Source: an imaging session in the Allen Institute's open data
# When a mouse stops running, inhibitory activity in upper visual cortex slowly changes hands

A mouse stops running, and within five seconds most inhibitory neurons in its visual cortex have quietened. The wheel then stays still, but the circuit keeps changing. About one inhibitory cell in ten, nearly all of them close to the brain surface, climbs for the next half minute or more until its signal above baseline is about three times what it was during running. Over a similar period most of the inhibitory population falls into bouts of a shared beat of 3.7 cycles per second. The fifth second of a rest and the fiftieth are different states of cortex.

This slow handover could be seen because the mouse abandoned its task after 16 minutes and spent the rest of the hour alternating between running and long rests. All measurements below come from this one session in one mouse. Results from other work are cited, and guesses are marked as such.

## The circuit and the experiment

Inhibitory neurons determine how strongly, and when, cortical pyramidal cells can fire. Parvalbumin basket cells inhibit cell bodies. Somatostatin cells mostly inhibit dendrites. VIP cells mostly inhibit other inhibitory cells, and neurogliaform cells release GABA diffusely, especially in layer 1. In primary visual cortex these cells respond both to the image and to the animal's state. Running raises activity in parvalbumin, somatostatin and VIP cells during visual stimulation (Pakan et al., 2016, eLife), while certain finer subtypes prefer quiet rest (Bugeon et al., 2022, Nature).

Here a 16-week-old female mouse expressed the calcium indicator jGCaMP8s in inhibitory neurons of all classes, so no cell's class is known. A two-photon microscope followed 490 cell bodies in a column of primary visual cortex 400 µm wide, about 11 times per second. Its eight planes lay 45 to 326 µm deep, from layer 1 to roughly the top of layer 4. Activity is given as ΔF/F, the fractional rise in fluorescence above baseline, or in standard deviations (SD) of a cell's own signal.

The mouse was at the first stage of training in which it must earn its water. In this protocol a stationary, full-screen grating stays on continuously and occasionally turns by 90° (Groblewski et al., 2020, Frontiers in Behavioral Neuroscience). A lick within one second of the change earns a drop. The session held 317 changes, typically 9 s apart.

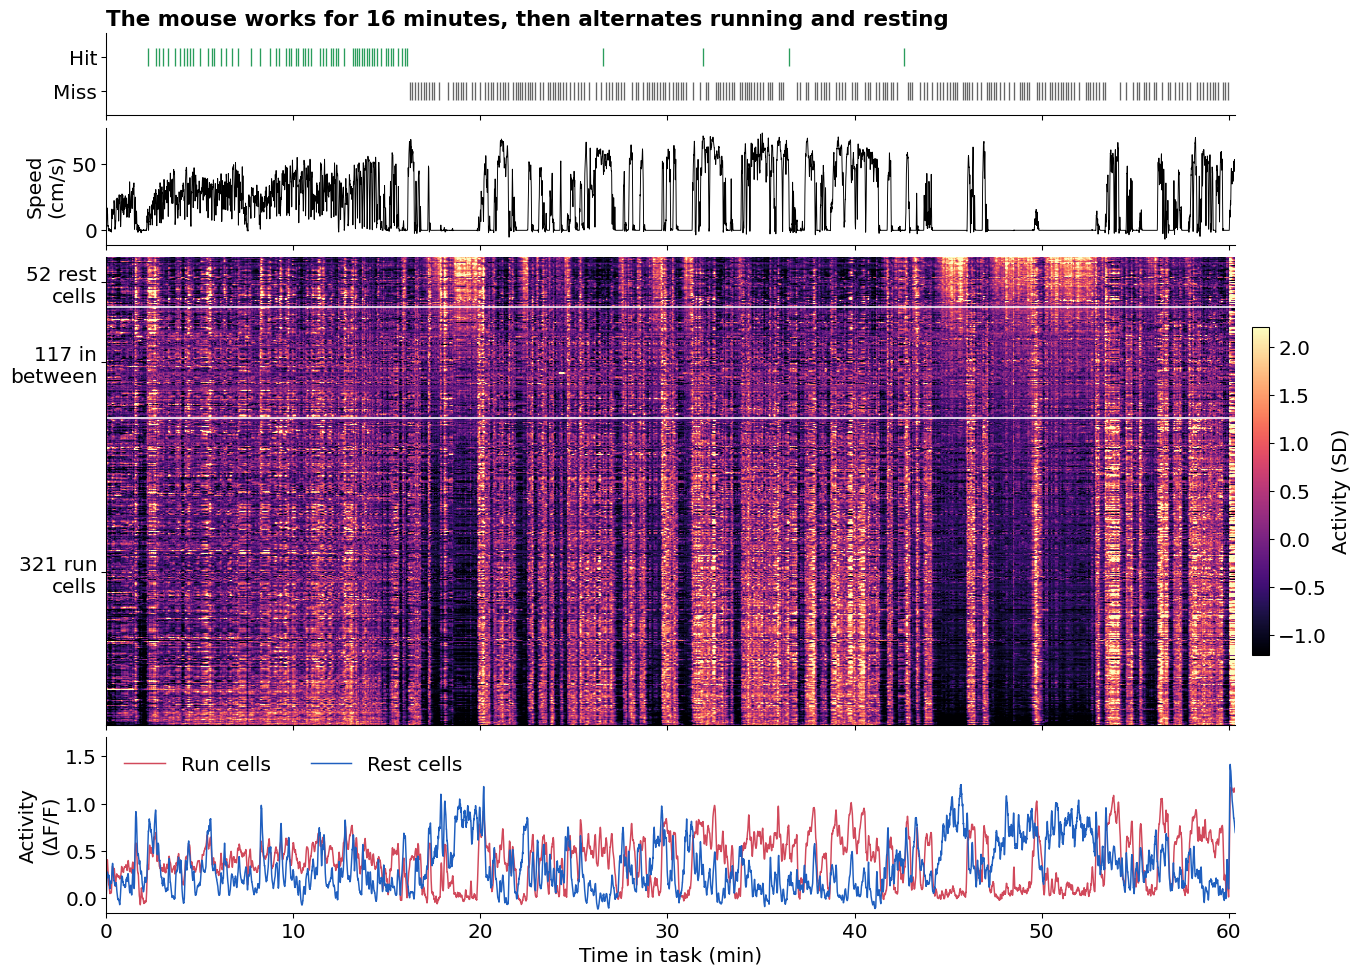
For 16 minutes the mouse ran most of the time and answered all 61 scored changes, with a median delay of 0.50 s. It also licked prematurely, but that habit alone would have caught only about a third of the changes. Then, from one trial to the next, it quit, and answered just 4 of the remaining 232. It had received about 0.64 ml of water. It still licked now and then, but did so promptly for only 5 of 19 free drops, which suggests it had largely lost interest in them. All 34 rests longer than 10 s came after this point. The longest lasted 171 s.

## A superficial minority climbs through each rest

The cells spread along a continuum of preference for running or resting. At one end, 321 "run cells" (66%) were at least half an SD more active during running than during long rest, meaning more than 20 s after the wheel stopped. At the other end, 52 "rest cells" (11%) showed the reverse. The preference was a stable trait: its values in the first 40 and the last 20 minutes correlated at 0.95 across cells.

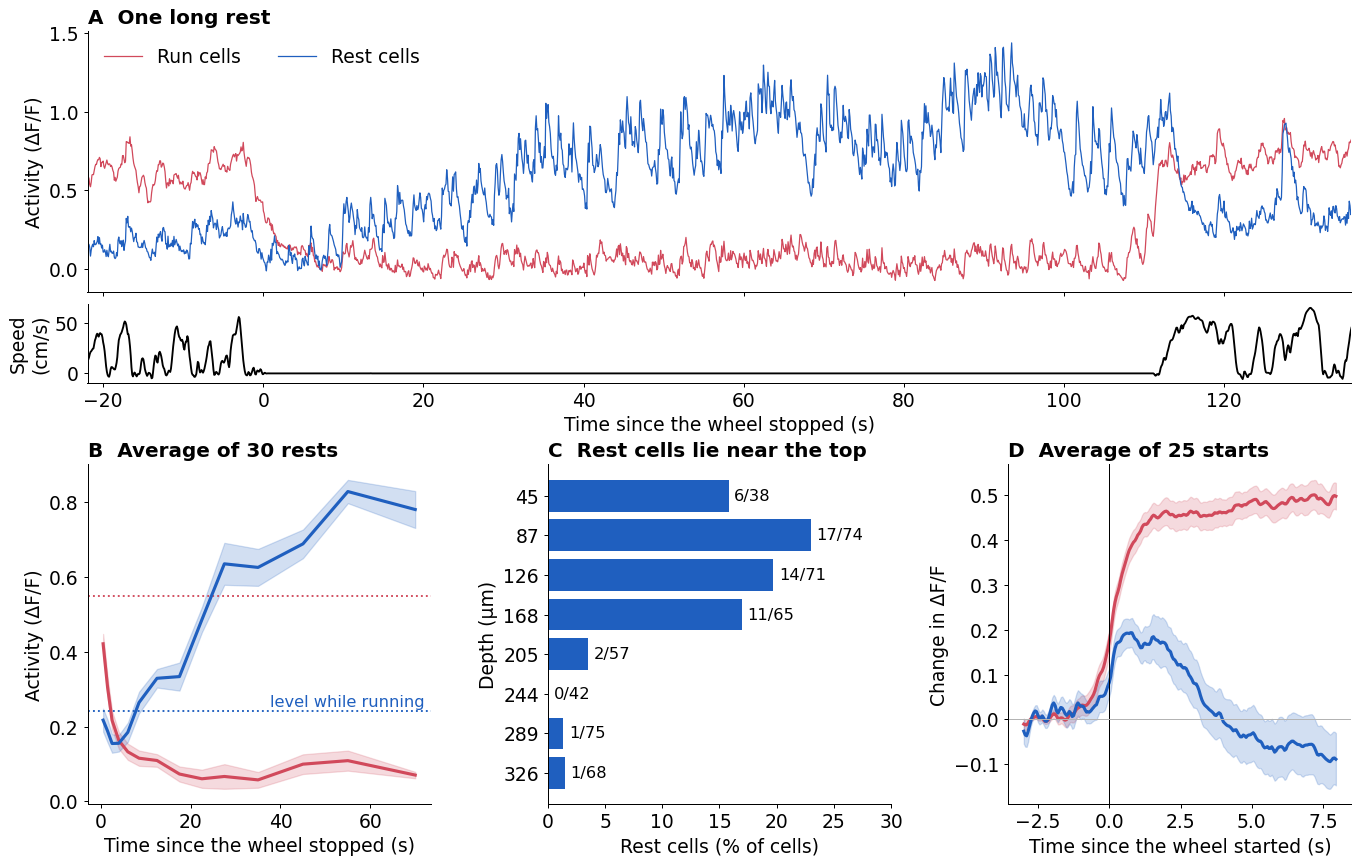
The two groups moved at very different speeds (panels A and B; dotted lines mark each group's level during running, and shading shows standard errors). Run cells fell from 0.55 ΔF/F during running to 0.16 within 3 to 5 s of a stop, and settled near 0.07. Rest cells averaged 0.24 during running and at first dipped too. They then climbed with a time constant of 26 s (95% interval 21 to 43 s), reaching 0.79 in rests that lasted beyond 40 s. For the first several seconds of a rest, therefore, both groups were low.

The climb appeared in 26 of the 28 rests longer than 15 s, each judged with cells identified from the other rests, and under all four gratings. Its late part is less certain, because only three of the rests in panel B exceeded a minute.

Rest cells were concentrated near the surface (panel C). They made up 48 of 248 cells (19%) down to 168 µm, but only 4 of 242 (2%) from 205 µm downward. Even near the surface they were too few to replace the activity lost: the upper four planes averaged 0.21 ΔF/F in long rest, half their running level. Glow from the surrounding mesh of axons and dendrites, the neuropil, may hide some deep rest cells. With that glow subtracted in full, the upper and lower shares were 25% and 7%. The climb itself belongs to the cell bodies. In uncorrected light, 51 of the 52 were brighter in long rest than in running, by a median of 15%, while the neuropil around them was 4.5% dimmer.

Other work suggests a mechanism. Inhibitory subtypes that prefer rest express more of the acetylcholine receptors that suppress firing (Bugeon et al., 2022), and the activity of cholinergic axons in cortex fades slowly after running ends (Reimer et al., 2016, Nature Communications). Rest cells may be escaping from a slowly fading cholinergic brake. Bugeon and colleagues found rest preference in parvalbumin basket cells and in particular somatostatin, neurogliaform and VIP subtypes, so these 52 cells could well be a mixture.

## At rest, nearly all the cells share a beat

Resting cells fluctuated together. The average correlation between the second-to-second fluctuations of two cells in separately scanned planes was about 0.10 during running and 0.22 in long rest (0.07 and 0.12 with the neuropil fully subtracted). Between two rest cells it reached 0.45. Rest cells surged together about 24 times a minute in long rest, against about five times a minute during running. Run cells joined these surges weakly. The two groups thus move in opposite directions over tens of seconds, but in the same direction from one second to the next.

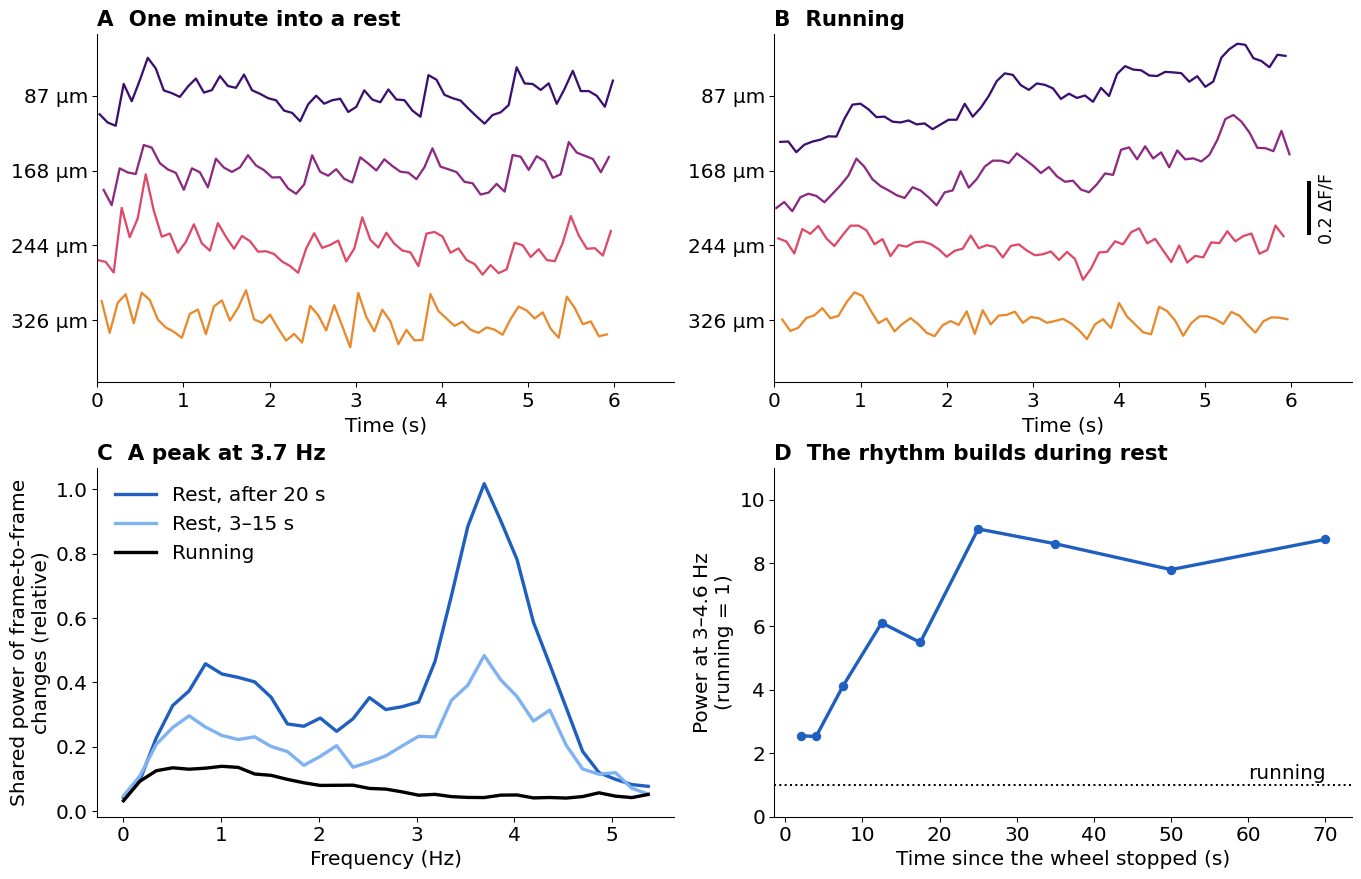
The resting activity also carried a faster rhythm, peaking at 3.7 Hz and visible in the average of each plane (panel A shows a strong example). It came in short trains and had no counterpart during running (panels B and C). In long rest, 442 of the 490 cells (90%) were locked to it beyond chance. Four fifths of those peaked within about 20 ms of the common beat, so the rhythm was nearly simultaneous throughout the column.

The rhythm also took time to develop (panel D). Its power was 2.5 times the running level in the first 5 s of rest and 8.6 times that level after 20 s. Vision contributed to it, since a grating change during rest doubled its power about 1 to 3 s later. But the slow build-up was just as clear more than 4 s after the latest change. The slower correlations behaved differently and were already complete 3 to 15 s after a stop.

Breathing can shake the brain at similar frequencies and was not measured, but movement is an unlikely cause. A shifting focus should brighten some cells while dimming others, whereas 98% of the locked cells brightened in the same half of the cycle. The average beat rose in about 100 ms and fell in about 170 ms, the lopsided shape expected of calcium entry. The neuropil carried the rhythm too, yet 375 cells remained locked with the neuropil fully subtracted.

Electrodes in mouse visual cortex record a 3 to 6 Hz rhythm during waking immobility. It is strongest in layer 4, entrains both excitatory and inhibitory cells, vanishes with movement, and often follows the end of a visual stimulus (Senzai et al., 2019, Neuron). The beat seen here is probably the same one, and volleys from the thalamus are a plausible source. It may help drive the rest cells, but within established rests their level followed its strength only weakly (correlation 0.23). Both may instead reflect a common decline in arousal.

## Run cells stir before the wheel does

Run cells anticipated the end of a rest (panel D of the second figure). In 21 of 25 starts that were not preceded by a grating change or a lick, they were already rising during the last half second of stillness. By the first detectable turn of the wheel they had covered about 40% of their rise. Cholinergic and noradrenergic axons also become active before walking begins (Reimer et al., 2016) and could supply this early drive. Small postural movements that left the wheel unmoved could contribute as well.

Rest cells did something their name would not predict. They rose at 23 of the 25 starts, and only sank below their earlier level about 4 s into the run. They could also be driven during running. While the mouse was working, they averaged 0.42 ΔF/F under one grating and 0.12 under another. When the stimulus ended at the close of the session, they averaged 1.05 even though the mouse was running at 38 cm/s. That single event coincided with the start of a run, however, and drove the run cells just as high.

Rest cells are therefore not simple detectors of stillness. One guess is that they receive the same fast excitation as their neighbours, along with a slower suppression that grows during sustained running in front of a grating. That suppression could be cholinergic. It could also come from somatostatin cells, whose responses to large stimuli increase with running (Dipoppa et al., 2018, Neuron).

## The deepest cells respond most to a change

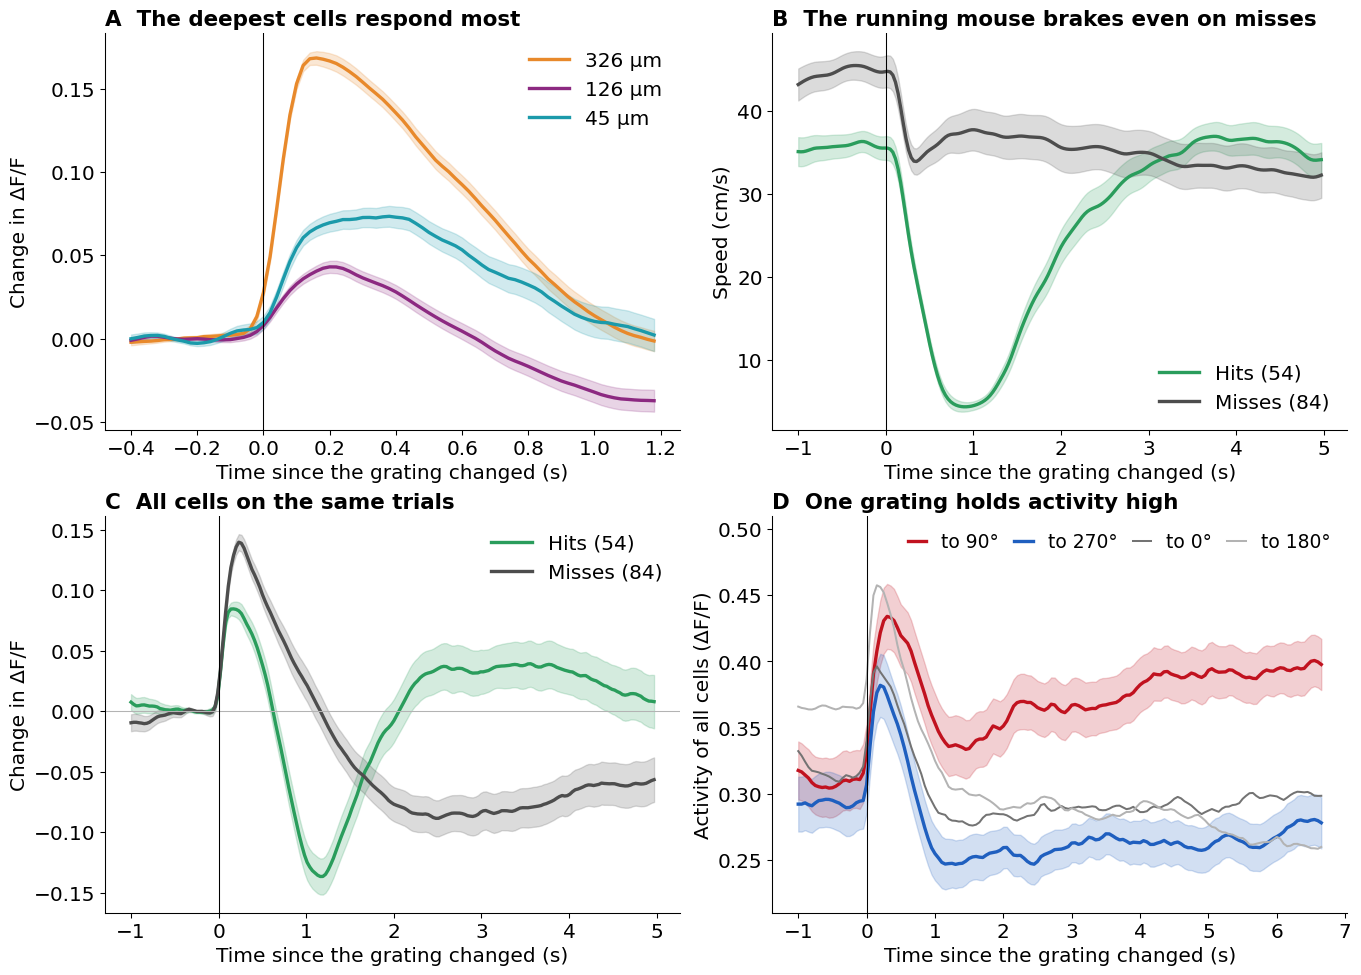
A grating change briefly excited 397 cells (81%) and suppressed 32 (7%). No cell responded reliably to 41 sham changes. The average response was 0.16 ΔF/F at 326 µm, four times the 0.04 at 126 µm, and it recovered somewhat to 0.07 in layer 1 (panel A). With the neuropil fully subtracted, two thirds of the cells were still excited and the deepest still responded most. Strongly responding cells reached half their peak in a median of about 55 ms in the deepest plane, and in about 60 to 80 ms in the planes between. The 13 such cells in layer 1 took roughly twice as long, a median of 110 to 130 ms, although four were as fast as the deep cells. The differences are more trustworthy than the absolute times, which are uncertain by tens of milliseconds.

This pattern fits strong feedforward inhibition near layer 4, where most thalamic input arrives. The slow layer 1 cells may be recruited by a longer route, or may simply keep firing for longer. They responded mainly during running, so they could also carry the mouse's own reaction to the change.

Rest roughly halved the population's response, from 0.13 ΔF/F on missed changes during running to 0.06. But it did not fade further as rest deepened: it was 0.05 in the first 20 s and 0.06 afterwards, with nearly the same pattern across cells (correlation 0.95). The visual response thus drops early, while the rest cells and the rhythm build slowly. The preserved response also argues against the mouse simply closing its eyes during long rests.

## The change still gets through after the mouse quits

The mouse kept reacting to the changes it no longer reported. On 76 of 84 misses that occurred during running, it briefly slowed, whereas slowing at random moments occurred only half the time. The slowing averaged 10 cm/s, began about 0.1 s after the change, and persisted to the end of the hour (panel B). Hits began with almost the same braking, which then continued nearly to a stop.

The inhibitory cells showed no loss of signal either. Their response was larger on running misses than on running hits, 0.13 against 0.08 ΔF/F (panel C). Part of that gap reflects faster running during misses, and at matched speeds it narrowed to 0.12 against 0.09. The remainder need not be due to quitting, because the misses came later and signals grew over the hour. The first tenth of a second of the response was essentially equal. The failure to lick probably arose downstream, perhaps in circuits that decide whether water is worth the effort.

Hits and misses diverged further after the first half second. As the mouse stopped to drink, the population fell 0.30 SD below its earlier level. It fell only 0.06 SD during unrewarded stops in the working period, but those were shorter and followed no grating change. A fall does not require reward, since misses brought one of 0.2 SD about a second later, even when the mouse kept running. Only hits were followed by a rebound, 2 to 3.5 s after the change. It measured 0.25 SD in the top two planes and 0.17 in the bottom two, but only 0.01 in the middle four. Reward is known to recruit VIP cells across cortex (Szadai et al., 2022, eLife), which might explain the superficial rebound. Here, however, reward cannot be cleanly separated from drinking and from the return to running.

## One stationary grating holds inhibitory activity high

The four gratings were rotated by 0°, 90°, 180° and 270°. The 90° and 270° gratings have the same orientation, so a circuit concerned only with orientation should treat them alike. These cells treated them as the two extremes (panel D). Between 3 and 6.5 s after a change, long after the initial response, the population averaged 0.38 ΔF/F under the 90° grating and 0.27 under the 270° grating. The other two gave 0.29 and 0.28.

With running and rest accounted for, 303 cells (62%) were reliably more active under 90° than under 270°, and only 47 (10%) showed the reverse. This late activity distinguished the two gratings on 98% of held-out trials, where chance is 50%. The 0° and 180° gratings split the cells far more evenly, 85 against 65, yet they too could be told apart, on 89% of trials.

The bias toward 90° was present while the mouse worked (0.51 against 0.27) and while it sat motionless (0.24 against 0.13), and was proportionally weaker during later running (0.48 against 0.37). It survived full subtraction of the neuropil. Its depth profile differed from that of the change response: it peaked at 244 µm (0.51 SD) and was weakest at 326 µm (0.09 SD).

The likeliest explanation is the position of the stripes. A half turn can swap a grating's black and white bars, and a column this small views only one patch of the screen. Inhibitory cells that pool their neighbours' activity would all inherit whatever lies in that patch, whether a dark bar, a bright bar or an edge. This remains a guess, since neither receptive fields nor eye position were available. Whatever its source, local inhibitory activity stayed tied to the particular image for seconds after anything on the screen had moved.

## What this session adds

In this column, inhibitory cells worked on at least three timescales. A visual change recruited most cells within about a tenth of a second. Starting or stopping a run switched two thirds of them within seconds. Continued rest brought in a superficial minority and a column-wide rhythm over tens of seconds. A comparison of running with short pauses would miss the rest cells almost entirely, because early in a pause they are no more active than during running.

Pyramidal cells and the pupil were not measured, and every long rest came after the mouse had quit, so drowsiness and satiety cannot be told apart. If the rest cells contact different targets from the run cells, then a resting mouse's upper cortical layers receive inhibition in different places as the rest goes on. Identifying these cells by their genes would be the first test of that idea.

